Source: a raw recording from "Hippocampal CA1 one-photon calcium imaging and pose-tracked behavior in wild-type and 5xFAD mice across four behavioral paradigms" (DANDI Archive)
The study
The authors imaged dorsal hippocampal CA1 in freely moving wild-type and 5xFAD (Alzheimer's model) mice in open fields and a contextual fear task, some with saline or the NMDA-receptor blocker MK-801. The collection is meant for asking how CA1 cells represent place, movement, objects and context across days, genotypes and treatments.

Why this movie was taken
It is the pre-exposure session (S1) of the fear task, a week before any shock or injection in that task. Mouse F54 is a wild-type male, 11 months old. GCaMP6s brightens as calcium rises; it is imaged by one-photon miniscope through a GRIN lens. Left: fluorescence. Right: local dF/F above each pixel's 30th percentile, diffuse background removed, black 0 to white +7.6%; field-wide changes show only on the left. The 59.43 s clip starts 75 s into the session; 178 frames, each averaging 10 raw frames (about 0.34 s), motion-corrected; 2.5 µm per pixel. Brief events are blurred by averaging, and bleaching is uncorrected. Behaviour is not shown; freezing was scored at 29.7-30.9, 50.0-51.0, 54.7-56.0, 56.7-57.7 and 58.1-59.4 s.

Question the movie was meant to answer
Where and when does local calcium signal change in CA1 during first exploration of the chamber, and does it vary with movement or freezing?

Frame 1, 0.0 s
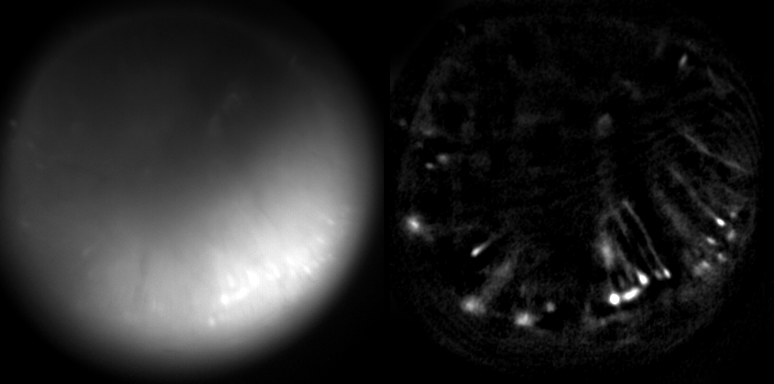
CA1 pyramidal cells carry the hippocampal output code for place and context. Inputs from CA3 and entorhinal cortex excite their dendrites, and when a cell fires, voltage-gated channels (plus NMDA receptors at active synapses) admit calcium, which GCaMP6s reports with a decay of a second or more. In other studies, exploring a new chamber recruits sparse sets of place cells whose firing depends on location and running. This clip asks which cells act, when, and whether that changes with movement and brief pauses, before any shock has given the chamber meaning.

The layer appears to be seen partly edge-on: compact, probable cell bodies lie along a curved band near the lens margin, and thin processes run inward from several of them for roughly 200 µm. That length and parallel order suggest apical dendrites crossing stratum radiatum, though the anatomy is not confirmed.

A small subset is already active while no freezing is scored. Neighbouring somata on the lower arc are strongly elevated, with calcium raised along attached dendrites too, as back-propagating spikes could produce. Other cells are scattered along the flanks, and most tissue is near baseline. The broad glow in raw fluorescence is mostly out-of-focus neuropil and expression, so its static brightness does not itself show activity.

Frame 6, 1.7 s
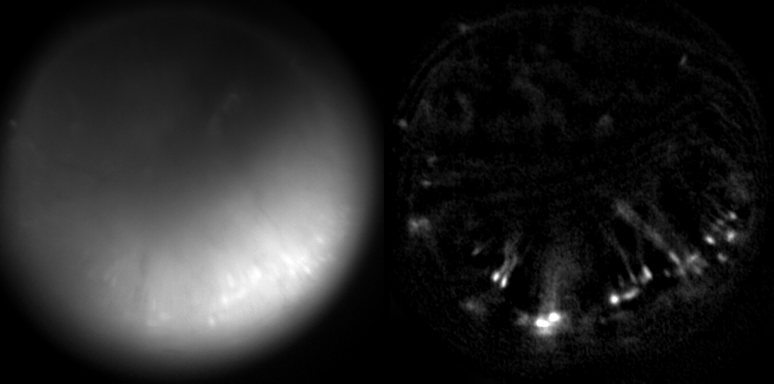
Activity is passing from one small set of CA1 cells to another, which fits sparse coding, with each cell firing a brief burst. The lower-arc group is winding down: its long dendrites fade mostly within about 1 s, while the somata dim more slowly and are still elevated. Thin dendrites have a high surface-to-volume ratio and probably clear calcium faster, although their weaker signal would also sink into background sooner.

Meanwhile, new cells rise abruptly. On the left flank, one or two cells light up with their diverging processes at about 1.0 s. At the bottom of the arc, one soma rises at 1.3 s and a neighbour joins by 1.7 s, with a diffuse haze inward that probably mixes their dendrites and out-of-focus neuropil. A process farther right also brightens, while the right-flank somata stay active.

These staggered onsets argue against one synchronous population burst. No freezing is scored, so place or movement tuning is possible, but the mouse's position is not shown.

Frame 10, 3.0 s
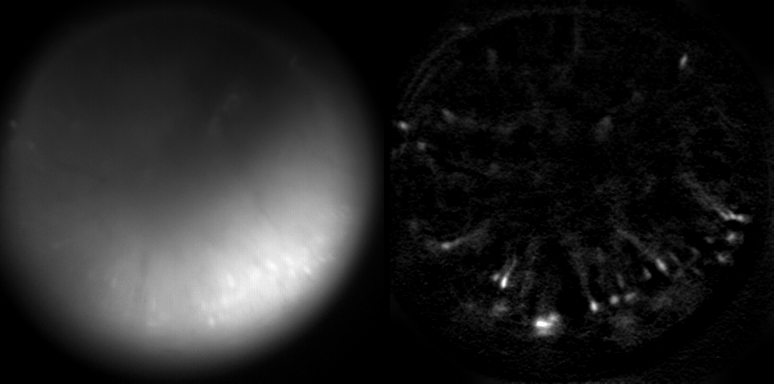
CA1 keeps recruiting cells a few at a time while earlier responders run down. A cell or small group on the right flank lights up with its inward processes, faintly at 2.0 s and clearly by 2.4 s. At 2.7 s two lower-arc cells, roughly 200 µm apart, switch on in the same frame, although the active cells between them only keep fading. At 3.0 s a left-flank cell follows with its own process. Near-simultaneous firing of separated cells could reflect shared input or chance; neighbours need not share tuning.

In each new cell, soma and process brighten together within a frame. Back-propagating spikes would do this in milliseconds, so 0.34 s averaging cannot show which compartment led.

The bottom pair loses its inward haze well before its somata, again consistent with faster dendritic decay. One soma of the pair dims sooner than the other, suggesting separate firing histories. No freezing is scored, but the body-motion index drops from 366 over the first 2 s to 95 over the next 2 s, and the active share of the cell band halves between 1.7 and 3.0 s. Recruitment therefore thins as the mouse slows, without stopping.

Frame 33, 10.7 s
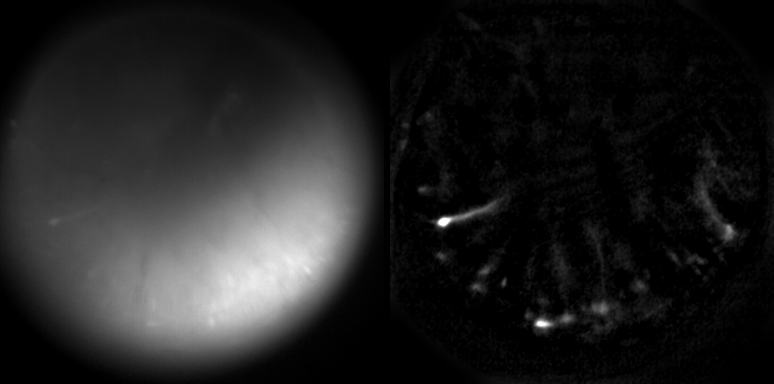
CA1's active set shrinks further while the mouse moves little (body-motion index 44-152 until 10 s, no freezing scored), yet its members keep changing and some fire again. On the right flank, one soma lights up at 3.4 s and stays intense, with paired dendrites filled for about 200 µm. Those dendrites are faint by 5.7 s, but the soma stays raised until about 8 s. This strengthens the earlier soma-dendrite difference, although continued weak firing could also hold somatic calcium up.

A cluster on the lower right, with one long dendrite, takes over around 6.7-8.1 s and then fades. A left-flank cell switches on by 8.7 s, dims by about 10 s and jumps again at 10.4 s, so it probably fired a second burst; it lies about 60 µm from the earlier left-flank responder. A right-flank neighbour of the 3.4 s cell also appears by 10.7 s.

One bottom soma dims and then rebrightens by 9.4 s. A lower-left cell, raised since 1.0 s, sinks at 8.7-9.1 s and rises again at 9.4 s. Renewed spiking probably explains both. Revisited or prolonged place fields would fit, but position is unknown.

Far inward of the cell band, a sharp-edged, soma-less patch about 90 µm across flashes at 8.7-9.4 s; its source is unresolved.

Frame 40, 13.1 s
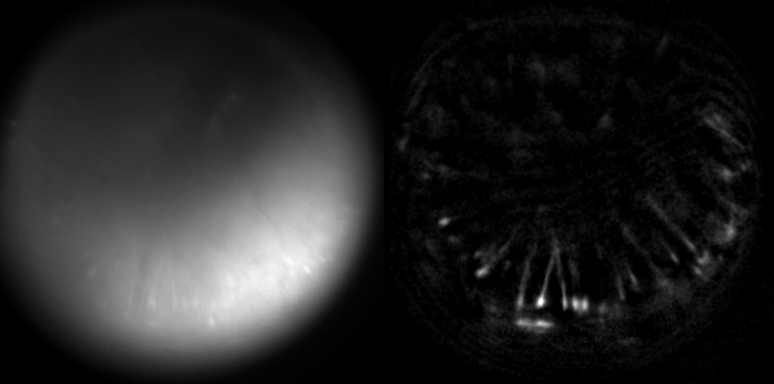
CA1 recruits cells faster than in the preceding seconds, but still in sequence, as the body-motion index climbs from 110 (8-10 s) to 273 and then 661 (12-14 s). A lower-arc cell switches on between 11.4 and 12.1 s, filling its soma and about 180 µm of apparent apical dendrite. One neighbour is active by 12.1 s, that neighbour's partner by 12.4 s, and a cell between them and the first by 12.8 s. By 13.1 s another cell on the opposite side of the first has a clear process, and a lower-left cell brightens. Processes also appear along the right arc. Drive that rises with movement, or a place favouring many cells, could raise activity like this. Onsets spread over a second or more argue against a single sharp-wave ripple, which typically lasts about 0.1 s.

The left-flank cell's dendrite fades by about 12.1 s while its soma stays raised, as before.

The sharp-edged patch flashes again at 11.1 s with the outline it had at 8.7 s, rising within one frame, beside hazier patches roughly 100 µm wide; all mostly fade by 12.8 s. The repeat favours a resident source, such as an out-of-focus cell, dendrites or glia.

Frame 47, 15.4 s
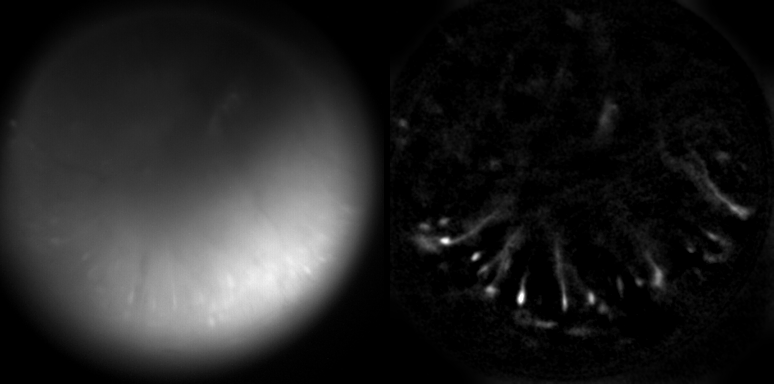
CA1's raised activity continues as a relay rather than building to a synchronous peak, and outlasts the movement peak: the body-motion index falls from 661 to 233 after 14 s. As the cell that led the lower-arc group fades by about 13.8 s, its neighbour with the clear process at 13.1 s strengthens by 13.4 s. A cell roughly 250 µm away brightens strongly in that same frame, and another farther right peaks around 13.8-14.1 s. That cell's process widens as it runs inward for over 250 µm, as a branching apical dendrite would. Right-flank cells follow at 14.1 and 15.1 s. A left-flank cell is clear by 15.4 s, with about 200 µm of process; it lies within about 15 µm of the 3.0 s responder, so it may be the same cell.

One lower-arc cell nearly reaches baseline by 14.8 s, then brightens again with its dendrite at 15.1-15.4 s, strong evidence of a second burst. Within a continuing place field, bursts could repeat like this, but position is unknown and no freezing is scored.

A soma-less patch about 120 µm wide rises inward at 13.8-14.1 s and fades, leaving its source unresolved.

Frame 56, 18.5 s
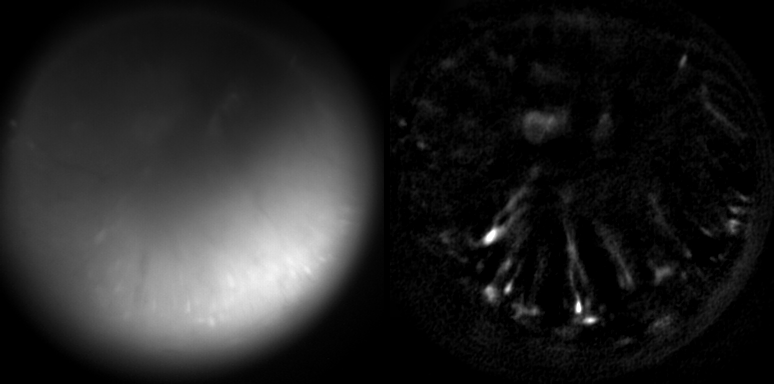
CA1 hands activity on again, with several responders decaying as new ones fire. The right-flank cell loses most of its dendritic signal by 16.1 s. The left-flank cell fades more gradually, and its soma is still raised at 17.5 s. A bottom cell then fills its soma and about 250 µm of apparent apical dendrite at 16.5 s and stays elevated, so it probably kept firing. By 18.1 s a soma about 50 µm away lights up, its process converging with the first. Separate onsets suggest two cells rather than one branching cell.

Also by 18.1 s, a different left-flank cell switches on. It brightens further by 18.5 s, showing two inward processes, probably branches of one apical dendrite. A lower-left cell had risen by 17.5 s.

A soma-less patch rises at 16.1 s and mostly fades by 16.8 s; another appears at 18.1 s roughly 110 µm away. The second coincides with the left-flank onset and could include distal dendrites, but no visible connection proves this. No freezing is scored, so this turnover needs no pause in behaviour.

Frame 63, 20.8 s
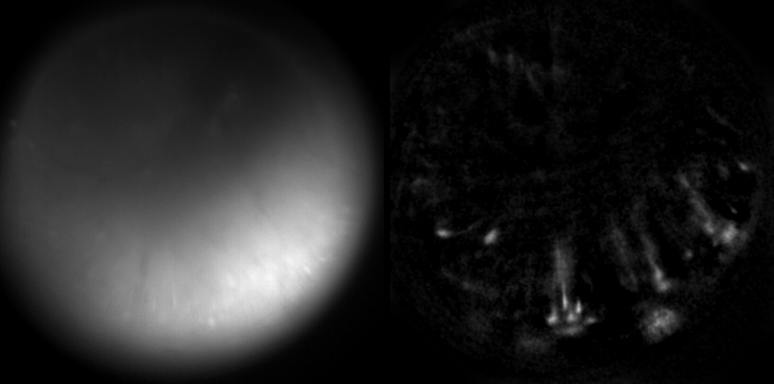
CA1's relay thins, then restarts as several sites along the arc fire together. A second left-flank cell, about 120 µm from the first, is clear by 19.1 s, and its process runs past the first soma toward the same inward strands. One of the two strands I called branches of one apical dendrite may therefore belong to this cell. It lies within about 15 µm of the soma raised at 15.4-17.5 s, so it is that cell firing again or an immediate neighbour. Two right-flank cells also fill soma and process at 19.1 s.

By 20.1 s most dendrites have faded while several somata stay raised. Recruitment resumes at 20.5 s with a process beside the bottom cell and a lower-right cell; by 20.8 s several bottom somata share a dendritic haze, and a right-flank group brightens. Shared drive is plausible, though chance is possible and no freezing is scored.

The soma-less inward patches fade before the left-flank dendrites do, weakening their link. A different patch, about 110 µm wide and outside the cell band, builds over roughly a second and persists; out-of-focus cells, basal dendrites or glia could produce it.

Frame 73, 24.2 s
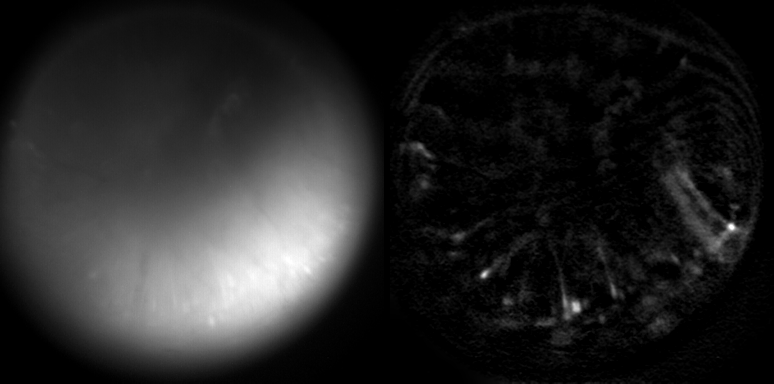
CA1 shows its broadest spread of co-active cells since the clip's first two seconds, then drops to a few sites and recruits again. The body-motion index climbs from 362 (20-22 s) to 638 (22-24 s), and raw fluorescence across the whole field rises about 8% between 19.8 and 21.5 s. By 21.5 s a cell high on the left flank fills its soma and a long process, while bottom and lower-right cells light up and a right-flank cell builds to its peak at 21.8 s with about 250 µm of apparent apical dendrite. Shared excitation during movement could raise cells and neuropil together, but peaks remain staggered. Rim ripples suggest residual motion, so the faintest right-flank processes are less certain.

Most dendrites fade by 23.2 s. At the bottom, a neighbour's soma is brighter by 22.5 s, and the first cell's dendrite brightens again at 23.5 s, so it probably fired a second burst.

By 24.2 s a new lower-left cell has switched on, and a broad right-flank dendritic band has appeared. It extends beyond one sharp soma, suggesting several cells, some out of focus. The patch outside the cell band wanes slowly; the sharp-edged inward patch seen at 8.7 and 11.1 s flashes again at 22.5-23.5 s.

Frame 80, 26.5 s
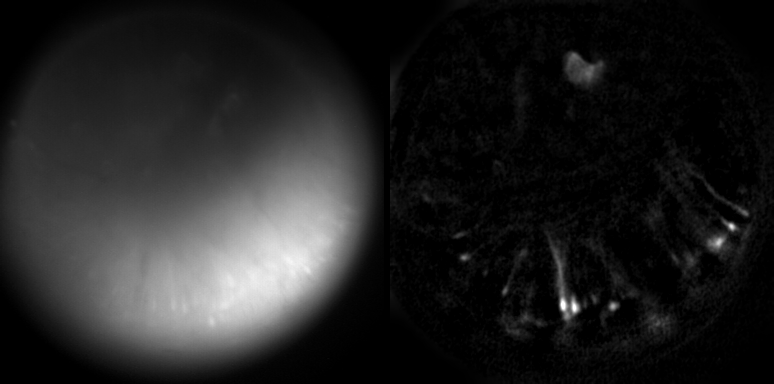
CA1 passes activity between close neighbours at the bottom of the arc while the right-flank group runs down. The right-flank soma and its dendrite intensify at 24.5-24.8 s, and most of that dendritic signal is gone by 26.2 s. An adjacent soma stays raised, supporting several cells within the broad band. By 26.2 s another thin right-flank process lights up.

At the bottom, one process is visible at 24.2-24.5 s before the soma at its base becomes intense at 24.8 s. Dendritic calcium could have led, but overlapping cells or a later somatic burst would look the same. In the established pair, one member flares by 25.2 s, and its partner about 25 µm away rises at 26.2 s, with about 190 µm of dendrite bright by 26.5 s. Both probably fired again, separately.

The sharp-edged inward patch, about 90 µm across, jumps within one frame at 25.9 s and fades over about a second, with the outline it had at 8.7, 11.1 and 22.8 s. Local raw fluorescence rises about 20% while its surround barely changes, so a resident source is likelier than a shift of focus; an out-of-focus neuron, dendrites or glia remain possible. No freezing is scored.

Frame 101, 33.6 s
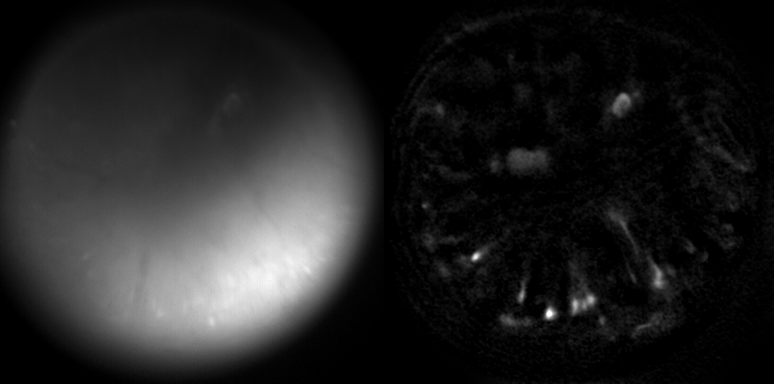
CA1 sinks to its sparsest state so far during the first scored freezing bout (29.7-30.9 s), then recruits several cells again. At 27.5 s the bottom pair and a right-flank soma still fill their dendrites. By 28.9 s, before freezing is scored, most of these have faded, leaving one bottom soma that decays slowly through 31.2 s. The decline then deepens within the bout: the active share of the cell band falls by more than half, and raw fluorescence drops about 5% across the whole field by 30.6 s. Reduced excitatory drive as movement stops could explain this, although focus or blood-flow changes could dim the field too. Firing may not stop altogether: the thin right-flank process seen at 26.5 s brightens again from 29.6 s and peaks at 30.2 s.

From 31.6 s, after freezing ends, cells return. By 32.2 s that last bottom soma flares again beside two other bright somata with a shared dendritic haze, as whole-field fluorescence recovers by about 8% and the body-motion index jumps from 193 to 694 (32-34 s). By 33.6 s two of the three have dimmed, and lower-left and lower-right cells are active, the latter with about 200 µm of apparent dendrite. Resumed movement or new place input may drive this.

The sharp-edged patch reappears faintly in the same place by about 31.9 s, again favouring a resident source of unresolved type.

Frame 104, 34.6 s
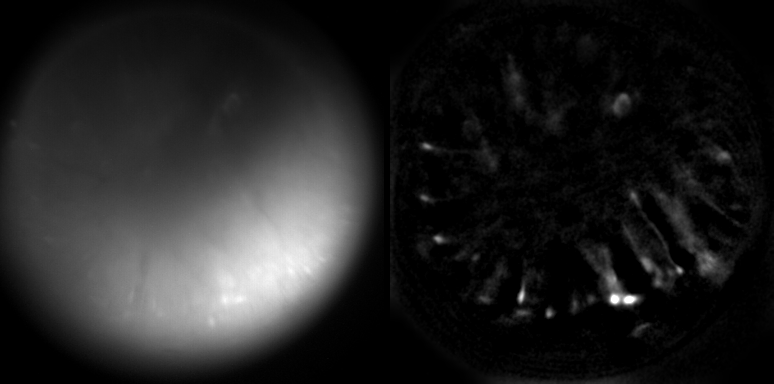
CA1 launches another staggered burst of recruitment about 3 s after the freezing bout ended, at the clip's highest body motion so far (index 694 at 32-34 s), so renewed movement is a plausible drive. A high right-flank cell or group fills its inward processes at 33.9 s, as a lower-left cell flares. At 34.2 s two lower-arc somata about 35 µm apart switch on in the same frame beneath a shared dendritic band, and they are brighter still at 34.6 s, suggesting further firing. The neighbouring trio dims meanwhile. The active set is still smaller than in the surges near 1.7, 21.8 and 24.5 s, so it does not simply scale with body motion; place may matter too.

Three left-flank cells appear one after another, at 33.9, 34.2 and 34.6 s, along about 240 µm. That spread is far slower than theta waves travel in other recordings, so chance or separate place tuning is likelier than a wave.

On the lower right, a thin process spans about 220 µm between a small soma and a brighter inner end; local dendritic calcium could add to back-propagated calcium there, or branches may overlap.

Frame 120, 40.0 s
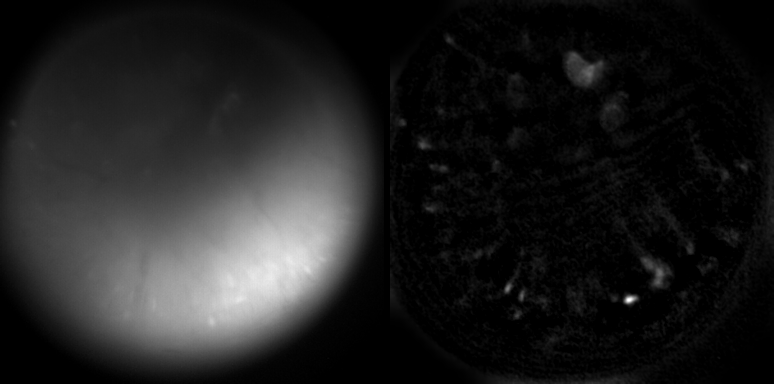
CA1's large active set runs down over about 5 s with no freezing scored, as body motion falls (index 291 at 34-36 s, then 182, 267 and 152 by 40-42 s). By 40 s the band is nearly as sparse as around the freezing bout, so a lull goes with low movement and does not require a scored freeze. Reduced drive as the mouse slows or leaves a preferred place could explain it; position is unknown.

The two lower-arc somata that switched on together now separate: one dims from about 36.3 s and is nearly gone by 40.0 s, while its neighbour stays bright. That is long for a single GCaMP6s transient, so the survivor probably kept spiking, although its dendritic band has faded.

Some cells fire again during the decline. Two lower-left cells fill adjacent dendrites by 35.6 s; one then rebrightens with its process at 38.3 s while its partner dims. A lower-right cluster also flares, showing a clear dendrite by 38.9 s.

At 40.0 s the sharp-edged, soma-less patch inward of the cell band flashes again in the same place and outline. It brightens as most cells are quiet, so it need not follow local somatic firing; its source remains unresolved.

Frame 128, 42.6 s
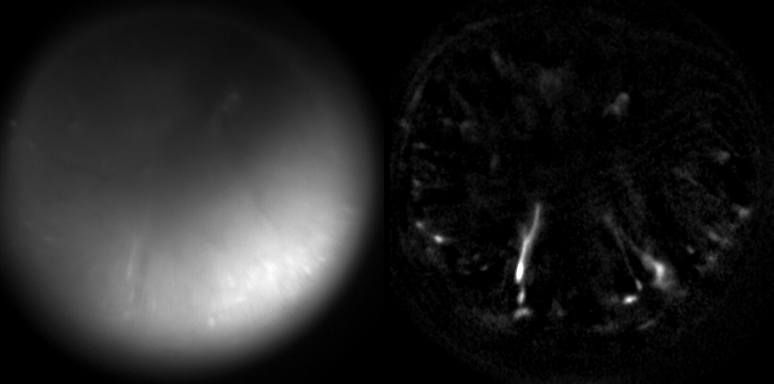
CA1 ends its lull by re-recruiting cells one after another, still with no freezing scored, as movement returns: the body-motion index rises from 152 (40-42 s) to 342 (42-44 s). Whole-field fluorescence climbs too from about 41.6 s, so neuropil probably joins in, and shared drive with movement or entry into new place fields could underlie both. A lower-right cell leads at 40.3 s, before this rise. The lower-left cell and the lower-right cluster follow by 41.0 s, a right-flank cell with its process at 41.3 s, and neighbouring left-flank cells by 42.3 s.

The strongest response comes at the lower left. The soma active since 41.0 s dims as a bright spot about 70 µm inward and a roughly 200 µm process intensify through 42.6 s. A second, deeper-lying cell would explain this, as would strong calcium entry in the first cell's apical dendrite.

On the lower right, the cluster's broad dendritic band fades after 42.3 s while a thin process leading to another small soma emerges, suggesting separate cells.

The sharp-edged patch fades by 41.6 s. A smaller one persists where raw fluorescence shows a faint fixed structure, favouring a resident cell or process, although a focus shift could contribute.

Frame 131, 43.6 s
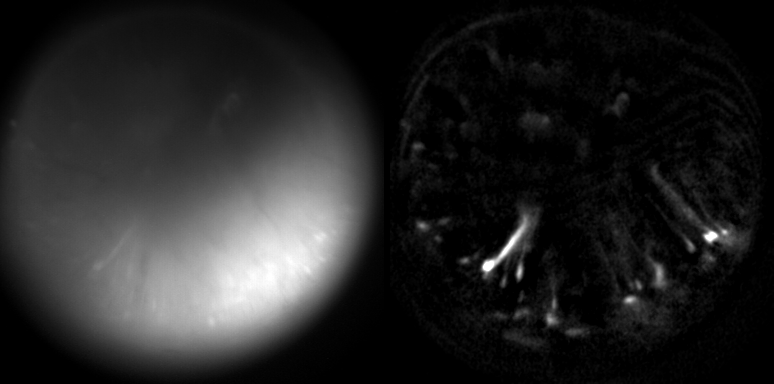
CA1 passes its strongest activity between lower-left neighbours while a right-flank group joins, so the recruitment that ended the lull continues without freezing. A small soma beside the leading lower-left process appears by 43.0 s. A third cell, about 90 µm from the leader, is faint at 43.3 s and intense by 43.6 s, with roughly 185 µm of apparent apical dendrite filled. Its rise over two frames fits a burst still adding spikes, or one that began late in a frame.

The leader's process fades while its bright spot remains, the soma-dendrite pattern seen before. This favours my earlier suggestion of a separate cell over a dendritic hot spot. The three processes converge inward, as dendrites from a curved cell layer might.

On the right flank, a soma and about 260 µm of process light up at 43.3 s and intensify, beside a thinner process. At the bottom, a spot and thin process precede a brighter soma about 50 µm outward; two overlapping cells or dendrite-first calcium could explain that order. The lower-right cluster dims.

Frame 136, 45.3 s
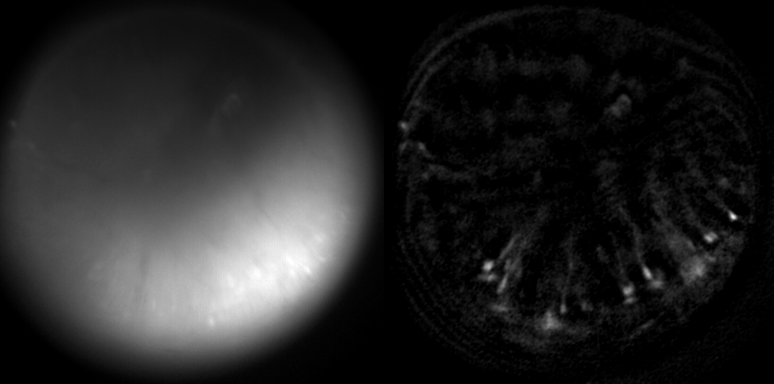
CA1 shifts its strongest activity from the lower-left cells to several cells on the lower right and right flank, with no freezing scored. The lower-left cell that peaked at 43.6 s loses most of its dendritic signal by 45.0 s while its soma stays raised, repeating the earlier decay pattern. A neighbouring process strengthens at 45.3 s, so firing there has not stopped.

On the lower right, a soma about 30 µm from an already active one lights up with its process at 44.3 s. Another switches on by 45.0 s beside the dimming cluster, and by 45.3 s it fills about 200 µm of apparent apical dendrite. On the right flank, a new cell appears at 44.7 s as its neighbour's process fades. These onsets do not advance steadily along the arc, so separate place tuning or shared drive is likelier than a travelling wave.

A lower-right haze without clear cell borders also grows, perhaps from out-of-focus cells or neuropil, though slight tissue motion could contribute.

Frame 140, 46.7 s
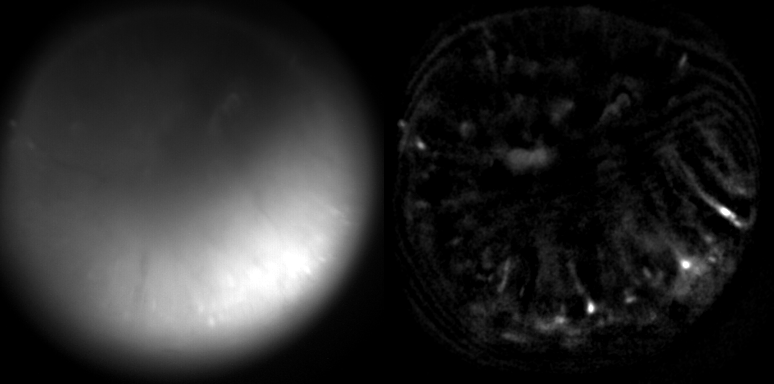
CA1 replaces most of the 45.3 s responders with strongly active cells along the arc, three of which, spanning about 400 µm, jump in the same 0.34 s frame at 45.7 s. A lower-arc cell fills its soma and about 185 µm of apparent apical dendrite in that single frame. A lower-right soma rises with it, out of the haze noted earlier, and brightens with its process through 46.0-46.3 s. The right-flank cell strengthens and fills over 200 µm of process. Shared drive could explain this overlap, but separate place fields or chance remain possible. Whole-field fluorescence, climbing since about 41.6 s, is now roughly 15% up, with the body-motion index steady near 350-370, so neuropil across the field probably shares the raised drive, though optical changes could add.

The lower-arc and lower-right dendrites weaken by 46.7 s while their somata stay bright, repeating the earlier compartment difference. The right-flank process remains strong, suggesting further spikes, although rim ripples make its faint parallel bands unreliable. The earlier lower-left and lower-right responders decay, and a left-flank soma brightens.

A soma-less patch about 100 µm wide appears inward at 46.7 s, at the site that flashed at 13.8, 16.1 and 33.6 s. No visible links join it to these cells; its source is unresolved.

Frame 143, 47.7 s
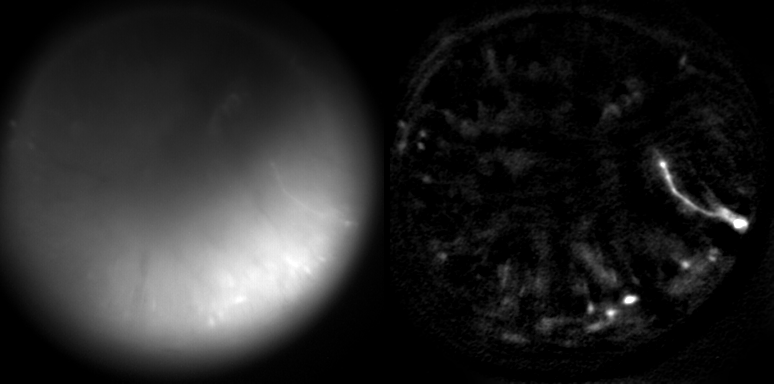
CA1's strongest response moves to a right-flank cell, probably a vigorous burst with spikes reaching far into its apical dendrite. A soma about 50 µm from the previous right-flank responder, faintly raised at 46.7 s, becomes intense at 47.0 s as about 260 µm of curving process fills, also visible in raw fluorescence. The process keeps brightening to 47.7 s, so firing probably continued; the soma is already at the display ceiling and cannot show this. The process's bright inner end could mark local calcium entry, such as a dendritic spike, but a branch point or a dendrite turning along the optical axis would look similar. The neighbour's process fades meanwhile.

At the bottom, one soma flares at 47.0 s; a thin process inward of it, probably its dendrite, fades by 47.7 s while the soma stays bright. Another soma about 70 µm away follows at 47.3-47.7 s, beneath a blurred, probably out-of-focus dendritic band.

The soma-less patch fades despite this strong firing, weakening any link to it. No freezing is scored.

